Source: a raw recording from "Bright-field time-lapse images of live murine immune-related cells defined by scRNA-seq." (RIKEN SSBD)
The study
Single live mouse cells were filmed in bright field, then isolated by an automated cell picker and profiled by single-cell RNA sequencing, which gave each cell its type. One set covers three cell lines (T cell, leukemia, hematopoietic progenitor); another covers primary blood CD4+ T, CD8+ T and B cells.

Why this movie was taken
It is one of many recordings in a collection pairing live-cell images with sequencing-defined types, and was not chosen for any event. It is centred on one cell assigned to the T cell line, apparently imaged in a mixture of the three lines (inferred from the file name). Nikon Ti2-E inverted microscope, 20x objective, one focal plane, no fluorescent marker; grey levels are optical contrast and depend on focus. 30 frames, 1 min apart, 0 to 29 min. The field is 32 x 32 µm, enlarged 4x from 100 x 100 pixels (0.08 µm per pixel as shown), so enlargement adds no real detail. Contrast is fixed; no frames were dropped or averaged. The crop appears re-centred on the cell in each frame, so travel cannot be measured. No treatment or control is recorded; medium, temperature and substrate are unknown.

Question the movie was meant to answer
What do the shape, outline and internal bright-field texture of this cell look like over 29 min, and do they change?

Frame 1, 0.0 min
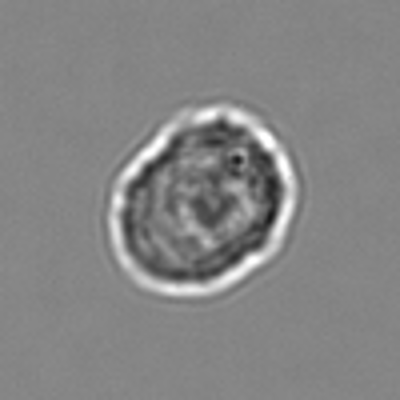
This is a single living mouse cell, assigned to a T cell line by sequencing. Such a cell holds a large nucleus in a fairly thin layer of cytoplasm with mitochondria, vesicles and some lipid droplets. Beneath its membrane, an actin–myosin cortex sets the surface tension: even tension rounds the cell, while local weakening or actin polymerisation lets it bulge, ruffle or polarise to crawl. Without a label, contrast comes from refractive index and focus, so the movie can test how steady the outline and interior remain over half an hour, but not which molecules act.

The cell now looks intact and only weakly polarised. It is about 13–15 µm across, larger than a typical resting blood lymphocyte and in keeping with a growing line. Its continuous refractile edge suggests a rounded body, loosely attached at most, with no lamellipodium, uropod or large bleb. The outline is not a perfect circle: shallow flattened stretches and a small notch suggest uneven cortical tension or slight surface folding. The interior is mottled, with no clear nuclear boundary, so the darker central patch could be nuclear material or overlying organelles. One compact, strongly refracting granule near the edge is probably a lipid droplet or vesicle. Nothing indicates division or death, though one frame cannot show motility.

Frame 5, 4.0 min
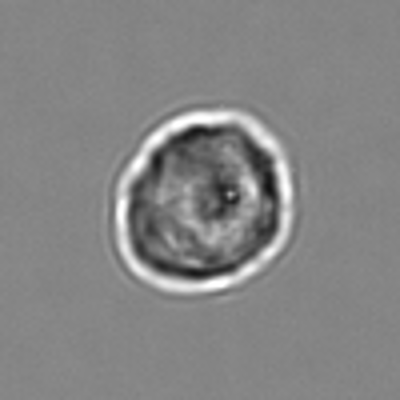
The cell is actively deforming its surface, but around a long axis that barely turns. By 1 min it has lengthened by about 0.7 µm and bulged at the end holding the granule. At 2 min a shallow waist sets off a smaller lobe at the opposite end; by 3 min one side of that waist remains, and by 4 min the cell is about 1 µm shorter and rounder again, with the lobe's end still slightly drawn out. Uneven actomyosin contraction is the likely cause: tightened cortex indents while cytoplasm is pushed into weaker regions. Rolling of a loosely attached cell could contribute, although the steady axis argues against large rotation in the image plane. The waist's reversal argues against cytokinesis.

The granule moves about 1.5–3 µm in one-minute steps, staying in the half of the cell away from the lobe. Cytoplasmic flow, motor transport or cell rocking could carry it. At 4 min no compact dark granule is visible; a bright-centred spot instead lies beside the central dark patch, about 2 µm from the granule's last position. It could be the same body at another height relative to focus, or a different one.

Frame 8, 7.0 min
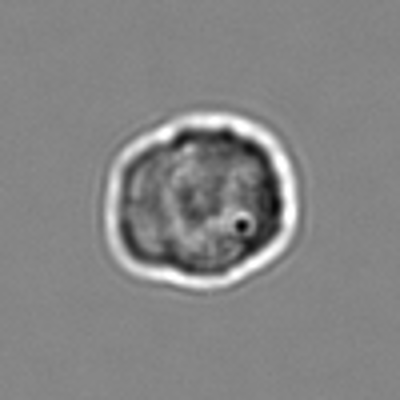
The cell keeps remodelling its surface locally, while its overall length stays near 14.7–14.8 µm and its long axis near the same direction. A small indentation near the granule at 5 min gives way to a blunt corner at 6 min; by 7 min the corner has smoothed and shallow notches on opposite sides set off a smaller lobe away from the granule. This resembles the 2 min waist and lies at the same end, so the cortex may be tightening and relaxing repeatedly there, although rocking could bring a lasting fold back into profile. The end is favoured but carries no spreading front, and with no deepening furrow, division remains unlikely.

Pale lines inside the cell at 6 min become a curved boundary inside the waist by 7 min, perhaps the nuclear edge, with the nucleus in the larger body and organelle-poor cytoplasm pushed into the lobe. A compact dark granule is near the edge again at 5 min, then moves about 3 µm between 6 and 7 min. It lies clear of the dark patch, so the two are not firmly linked, but flow, motor transport and rocking all remain possible. The 4 min bright spot is gone, which fits a change in height of this granule but does not prove it.

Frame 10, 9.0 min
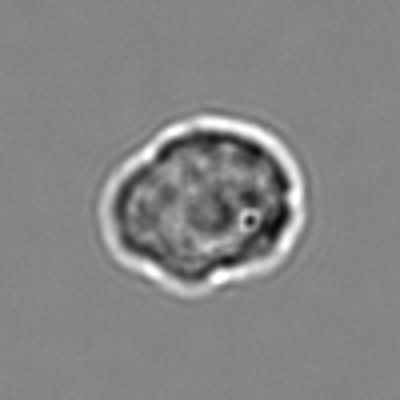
The cell has moved from one waist to several shallow lobes, so its cortex is now probably yielding in several places rather than tightening as one ring. At 8 min the waist is shallower, though the cell is hardly shorter. By 9 min it has lengthened by a little under 1 µm: the lobe away from the granule is set off again, a broad bump sits between two notches on one flank, and a small indentation lies near the granule. The lobe has returned at roughly the end where it stood at 2 and 7 min. The lobe and bump have a fainter rim than the main body, which may mean thinner edges or a different height. No furrow persists.

The granule shifts less than about 1 µm over these two minutes while the outline changes markedly. Rolling therefore explains this reshaping poorly, and local cortical activity fits better. The pale curved boundary is not maintained, so calling it the nuclear edge is doubtful. A rounded grey body about 3 µm wide near the centre could be a nucleolus or clustered organelles.

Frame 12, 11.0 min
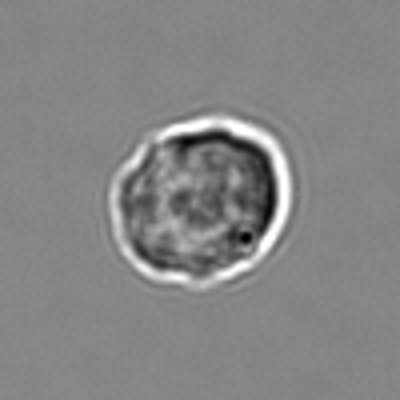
The cell has pulled its lobes back into a compact body, so the notched shape at 9 min was another brief excursion. At 10 min most of the notches are gone, but the cell is still a smooth, elongated oval about 15 µm long; only by 11 min has its long axis shortened, to about 1.3 µm less than at 9 min. Cortical tension has probably evened out, drawing cytoplasm back from the lobe. The projected area is about a tenth smaller, but the cell has more likely become taller or tilted than lost volume so quickly. New shallow indentations at 11 min show that the cortex has not come to rest.

The granule moves about 1 µm outward, then about 2 µm along the edge as the cell rounds, which again fits flow, transport or partial rolling. The rounded central body persists at 10 min but is a looser group of dark patches by 11 min. This favours clustered organelles over one compact nucleolus, though a change in height relative to focus could also break up its image.

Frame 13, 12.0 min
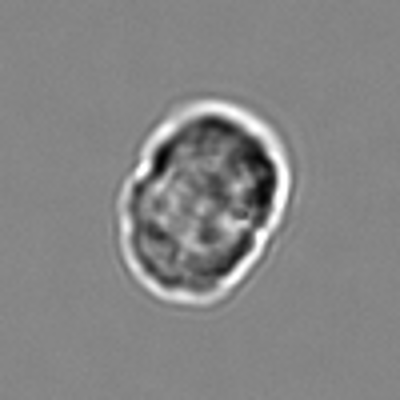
The cell has left its rounded state within a minute, lengthening by about 1.3 µm to roughly 15.5 µm while narrowing slightly, as its long axis swings by some 40°. Two shallow notches now face each other obliquely across the body, so the cortex has probably tightened along a partial belt and pushed cytoplasm toward both ends. This repeats the earlier waists, but here the two parts are more nearly equal. That alone does not indicate division: the notches are shallow, earlier ones reversed, and no spindle or separated chromatin can be seen.

The granule no longer appears as a compact dark spot. A fainter speckle beside a bright patch, about 2 µm from its last position and just inside one notch, may be the same body at another height, though its identity is uncertain. The central dark patches have also rearranged, and dense material now lies along the neighbouring flank. With so much of the interior changed at once, cell tilting or rolling could contribute alongside contraction-driven flow.

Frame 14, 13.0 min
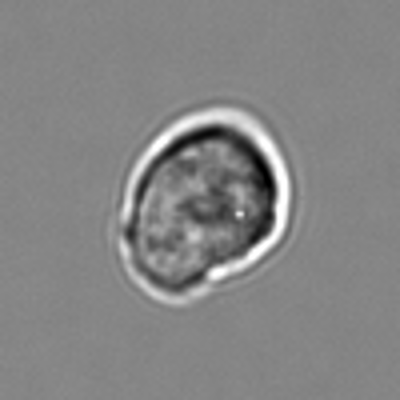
The cell has redistributed its constriction within a minute: the paired notches that split it nearly equally at 12 min now lie about 5 µm closer to one end, setting off a smaller lobe at broadly the end where earlier lobes formed. The larger body has smoothed and rounded, while its overall length is little changed. The cortical belt may have slid along the cell, as travelling actomyosin waves do in swimming fly fat body cells (PMC12148041), or relaxed in one place and tightened in another; one-minute sampling cannot separate these. Either would move cytoplasm between the two parts. Such a shift is further evidence against a cleavage furrow, which normally stays at one site and deepens.

A compact bright spot now sits where the faint speckle was, about 3 µm inside the edge. It may be the granule brought to a different height relative to focus, or a separate small body, so it is a weak guide to whether the whole cell rolled. The central dark patches have regrouped into an irregular cluster, consistent with organelles being stirred as the cell deforms.

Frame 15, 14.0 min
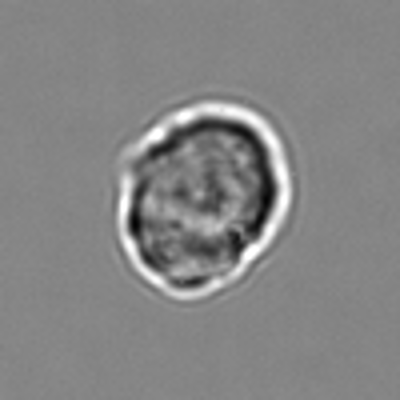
The cell has relaxed the off-centre constriction of 13 min and redistributed its deformation toward the larger body. On one flank the notch has smoothed away. On the other, a shallow indentation now lies about 3 µm back from the small lobe, which has merged into a broader end. This weakens the idea of a belt sliding steadily in one direction, and fits cortex that relaxes in one place as it tightens in another. Overall length has changed little.

A low corner with a faint, blurred rim now projects about 1 µm from the flank that was smooth, next to a slightly scalloped edge. It is probably a small ruffle, bleb or membrane fold, but no lamellipodium spreads from it.

The bright spot is gone. A dark granular patch with fine fringes, about 2 µm away beside the remaining indentation, may be the same granule at another height. The central dark cluster has split into looser patches, so organelle stirring, tilting or partial rolling all remain possible.

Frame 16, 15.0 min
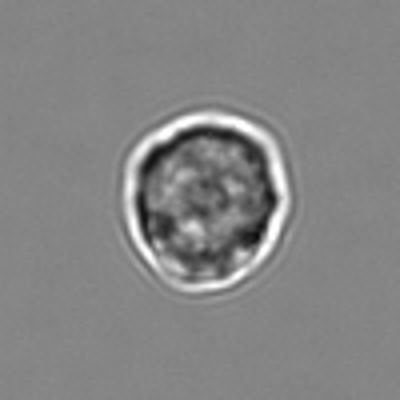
The cell has pulled back into a compact, nearly round body, ending the elongated phase that began at 12 min. Its long axis is about 1.5 µm shorter than a minute ago and its width has changed little, so cortical tension has probably evened out and drawn both ends in. As at 11 min, the smaller projected area more likely means a taller or tilted cell than lost volume. The indentation beside the former lobe has almost smoothed out, again unlike a cleavage furrow.

The blurred corner is gone and the rim there is continuous, so that projection was short-lived, fitting a small bleb, ruffle or fold that was retracted or moved out of profile. A small pointed corner now sits on the opposite flank, so the cortex is still not uniform.

Dark patches now lie near both flanks, with pale patches toward the former lobe end. The granule can no longer be identified confidently among them, so its path cannot help separate internal flow from cell rolling here.

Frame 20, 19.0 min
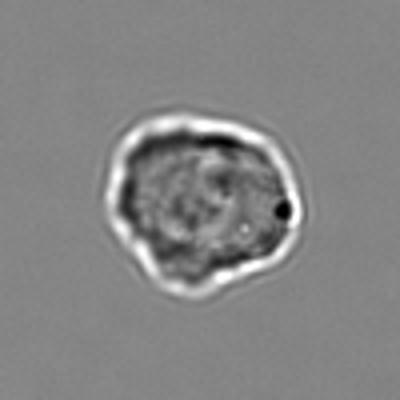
The cell holds its compact form for about two minutes, then becomes angular and spreads again, so rounding is a pause between bouts of cortical activity rather than an endpoint. At 16 min it is most nearly circular, about 13 by 12 µm, with its smallest profile so far and no trace of the long axis it kept through most of the first 14 min. A faint bulge on one flank is gone a minute later, probably a small bleb or fold. By 18 min two blunt corners flank a straightened edge; by 19 min the cell is about 15 µm long, with a low bump beside a shallow indentation, and its profile is almost a quarter larger than at 16 min. The rim's contrast is steady, so focus drift alone is an unlikely cause; a tall, rounded cell flattening or tilting fits better than rapid swelling, with unevenly tightening cortex squeezing cytoplasm outward.

A bright-centred body with a dark ring lies near the edge at 17 min and is not seen at 18 min. At 19 min a dark granule abuts the edge while a small bright spot lies about 3 µm away, so there are at least two such bodies. The rounded central patch is recognisable through 17 min, then breaks up, so a nucleolus remains possible alongside clustered organelles.

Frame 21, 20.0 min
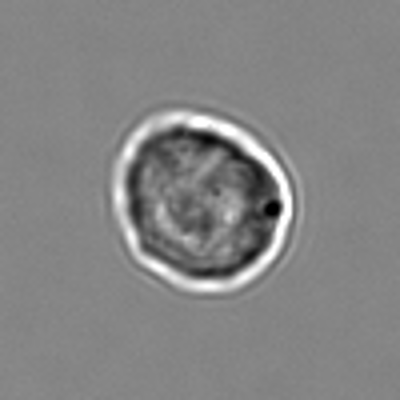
The cell has drawn itself back into a compact, rounded body within a minute, so the angular form at 19 min was another brief bout of cortical activity. Its long axis is about 1–1.5 µm shorter, while the low bump and its neighbouring indentation have merged into one smooth curve. Cortical tension has probably evened out, letting cytoplasm refill the indentation as the opposite shoulder was drawn in. A flattened stretch and a blunt corner remain, so the cortex is still not uniform.

The dark granule stays beside the same part of the edge, moving inward by less than 1 µm along with the retracting membrane. Large whole-cell rolling is therefore an unlikely cause of this rounding. The small bright spot is no longer distinct; a broader bright patch about 1.5 µm away may be the same body at another height, or a different one. The central dark patches have softened into a greyer cluster bordered by a pale arc, so organelle rearrangement and changing height remain possible.

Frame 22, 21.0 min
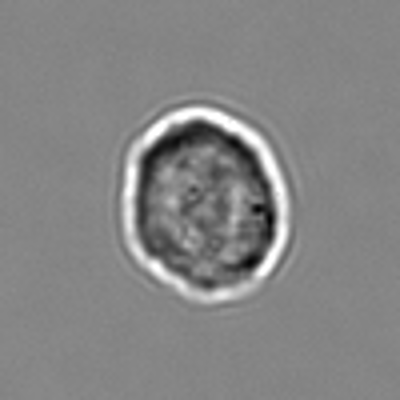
The cell has started another bout of deformation, squeezed across the axis that runs through the granule and pushed outward at right angles to it. It narrows in that direction by about 1 µm and extends by about 1 µm crosswise, becoming an angular oval roughly 15 µm long with almost the same projected area. Cortical tension has probably risen along the two flanks, displacing cytoplasm toward the ends. One end now bulges beside a shallow indentation, with a fainter rim that may be thinner or at a different height. This resembles the small lobes seen earlier, with no cleavage furrow or sustained front.

The long axis has swung noticeably, yet the probable granule keeps its side of the cell, so in-plane rotation explains the change poorly. The granule lies about 1 µm deeper inside the edge and looks smaller and less dense, with fine fringes, so it has probably changed height rather than content. The central patches have regrouped again, so local flow or modest tilting remains possible.

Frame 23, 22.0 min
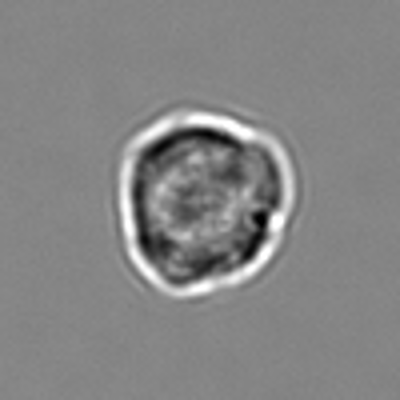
The cell has redirected its bulging within a minute, pushing a broad, low lobe out of the granule-bearing flank, which was being squeezed at 21 min. The lobe is about 7 µm across its base and stands about 1 µm further out, between a shallow notch and a sharper indentation beside the granule. Meanwhile the bulged end has been drawn in to a blunt corner, and the long axis shortens by under 1 µm as the cell widens. Cytoplasm has probably been displaced into a stretch of weaker cortex. The lobe's faint but continuous rim and sparse contents fit a broad bleb-like bulge, though a thin actin-driven protrusion is possible.

The granule shifts less than about 1 µm, so large rolling explains the lobe poorly. It looks larger and denser again, supporting a change in height. The very bright spot at the indentation is probably light bent by folded membrane, although a second granule cannot be excluded. A pale, speckled ring now surrounds the central patches, perhaps organelles around the nucleus.

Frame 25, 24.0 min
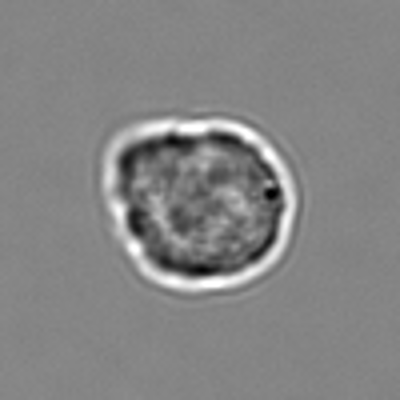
The cell has shifted its bulging from the granule-bearing flank to the opposite side within two minutes, so the 22 min lobe was another brief excursion rather than a new front. At 23 min that lobe becomes a more pointed corner, standing at least as far out as before, as the indentation beside the granule persists and the far end is drawn out to about 15 µm overall. By 24 min the corner and indentation have merged into a smooth curve, while a broad bulge with a fainter rim lies on the far side between two shallow notches. Cortical tension has probably recovered on one side and weakened or been outpushed on the other, moving cytoplasm across.

The granule becomes compact and about 2 µm deep at 23 min, then moves about 1.5 µm and meets the smoothed edge, consistent with flow or modest rolling. The bright spot at the fold is gone by 23 min, favouring bent light over a second granule there; the small one now beside the granule remains ambiguous. A greyer central zone with a pale border at 23 min could be the nucleus, but that border breaks up by 24 min.

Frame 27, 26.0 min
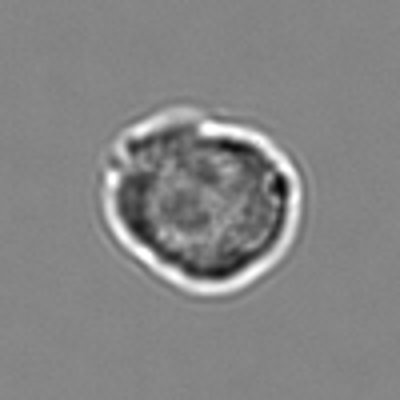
The cell keeps deforming the flank opposite the granule and, by 26 min, pushes out a sharply bounded lobe there. At 25 min the 24 min bulge has tightened into a blunt corner and one of its notches has smoothed. A minute later the lobe spans about 7 µm and stands roughly 1 µm proud, with an abrupt step in the rim at one shoulder and a narrow cleft at the other. Cytoplasm has probably pushed into a weakened or detached patch of cortex held at its margins, as in a broad bleb. Its faint rim and grainy contents would also suit an actin-driven protrusion or a membrane fold overlapping the body. This flank has stayed the most protruding side for three frames, ending the run of quickly changing shapes since 15 min and recalling the favoured, lobed end of the first 14 min, which also lay roughly opposite the granule. It is a persistent direction rather than a clear front.

The granule shifts by less than about 1 µm per minute, so large rolling is unlikely. It looks larger and meets the edge at 26 min. Grey central patches within a paler surround could be nucleoli or clustered organelles.

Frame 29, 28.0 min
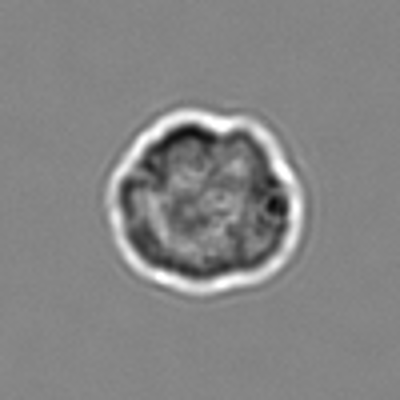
The cell has absorbed its sharply bounded lobe into a continuous outline, then begun puckering at several sites. By 27 min it is a smooth oval about 16 µm long: the cleft has filled out by almost 1 µm while the lobe beside the step has drawn in by only about half a micrometre, so the flank was evened out more than withdrawn. A small indentation appears on a neighbouring flank. By 28 min that has largely smoothed, and the cell is rounder but scalloped by shallow notches. The clearest notch lies near the lobe's former stepped shoulder, and the broad bulge beside it now has a strong, even rim. This fits bleb-like cortex being rebuilt and regaining tension; in other cells a bleb's new cortex is typically retracted over 1–2 min (PMC4632591). A lobe returning to the focal plane would look similar. No sustained front develops.

The granule moves nearly 2 µm inward as a compact round body at 27 min, then about 1.5 µm back outward. Such reversal fits local flow or slight rocking better than steady rolling. Dark streaks and a pale curved band near the former cleft could be a surface fold or a nuclear margin; their brief appearance leaves both uncertain.

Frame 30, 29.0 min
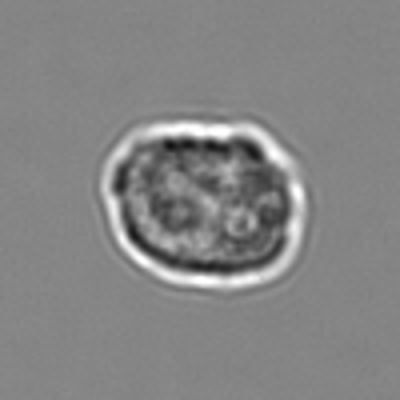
The cell ends the movie in another bout of reshaping, drawing in the broad bulge beside the 28 min notch and flattening that flank. It narrows by about 1.3 µm and lengthens by about 1 µm with almost no change in projected area, while the notches on the opposite flank smooth into one curve. Cortical tension has probably spread along both flanks, pushing cytoplasm toward the ends, and the end away from the granule is drawn out furthest. A small kink remains there.

The granule is no longer compact, but a broader, fainter dark patch with a pale border lies within about 0.5 µm of its former place near the edge, so it has probably moved out of focus rather than away. A pale ring about 2 µm wide with a dark centre, some 3 µm away, is therefore more likely a separate vesicle or droplet, though the two could have changed places between frames. The grey central patch persists with a paler core, so a nucleolus remains possible, while the pale curved band has gone.

Over 29 min, the cell repeatedly deformed and recovered without a lamellipodium, cleavage furrow or visible sign of death, consistent with a live, contractile cortex.

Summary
A T-lineage cell is shaped by its actin–myosin cortex: even tension rounds it, while uneven tension or local weakness lets cytoplasm push the surface outward. Over 29 min this living cell, about 12–16 µm across, repeatedly deformed and recovered. For most of the first 14 min it kept much the same long axis, and shallow waists or notches set off lobes at broadly the same end, away from the granule, at 2, 7, 9 and 13 min. It then rounded at 15–17 min, its profile shrinking by about 16% from 14 to 16 min and regrowing by almost a quarter by 19 min. Its shape was changeable until 23 min, with a low lobe on the granule-bearing flank at 22 min. From 24 min the opposite side protruded most; a sharply bounded lobe stood there at 26 min and was smoothed into the outline by 27 min. The cell ended oval and flattened along one flank.

Local contraction and relaxation probably drove these changes, with rolling, tilting or height changes contributing at times. Organelles were rearranged as the cell deformed. No waist deepened into a cleavage furrow, no spreading front formed, and no sign of death appeared.

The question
The movie answers the question partly. It clearly shows that the outline changes: it is slightly angular at 0 min, waisted at 12–13 min, nearly round at 16–17 min, lobed at 22 and 26 min, and oval at 29 min. The interior stays mottled, but its dark patches and granules regroup between frames. The nucleus cannot be outlined reliably.

One focal plane cannot separate real internal movement from changes in height, or volume from projected area. Re-centring hides migration, so a lack of visible polarity does not show that the cell stayed put. Two other T-line cells in the collection also notch and bulge repeatedly, whereas one leukemia cell extends long, thin-edged protrusions; so few cells cannot define what is typical of a type.

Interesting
1. A remembered axis, lost on rounding. Lobes returned to about the same end for 14 min, the outline then lost that axis as the cell rounded, and a protruding side was favoured again from 24 min. Both favoured sides lay roughly opposite the granule. This could mean a weak polarity in the cortex, or a cell held in one orientation and then tipped. The persistence is clear, its cause is not. Imaging actin, myosin and the nucleus or centrosome in three dimensions would tell them apart. Compact forms also recurred, but no regular rhythm stands out. In other animal cells cortical pulses often repeat every 60–200 s (PMC8982894), too fast to follow reliably at one frame per minute.

2. Bulging on one flank at 24–26 min. Successive bulges on the same flank, then smoothing by 27 min, could mean blebbing or brief polarisation. I am moderately confident in the local deformation, but not its mechanism. Membrane and actin labels would show whether actin fills the lobe from the start or returns later. Arp2/3 inhibition would be hard to read alone, because lowering Arp3 in primary T cells itself disrupts lamellipodia and promotes blebbing (PMC7028084).

3. More than one granule. A compact dark granule recurs near the edge, bright-centred spots appear at 4, 13 and 17 min, and both kinds are visible together at 19 min. At 29 min a pale ring lies apart from a diffuse dark patch where the granule had been. At least two lipid droplets or vesicles are therefore likely, each changing with height, but which is which between frames is uncertain. Rapid z-stacks with lipid and lysosome dyes would identify them, and microtubule disruption would test motor transport.

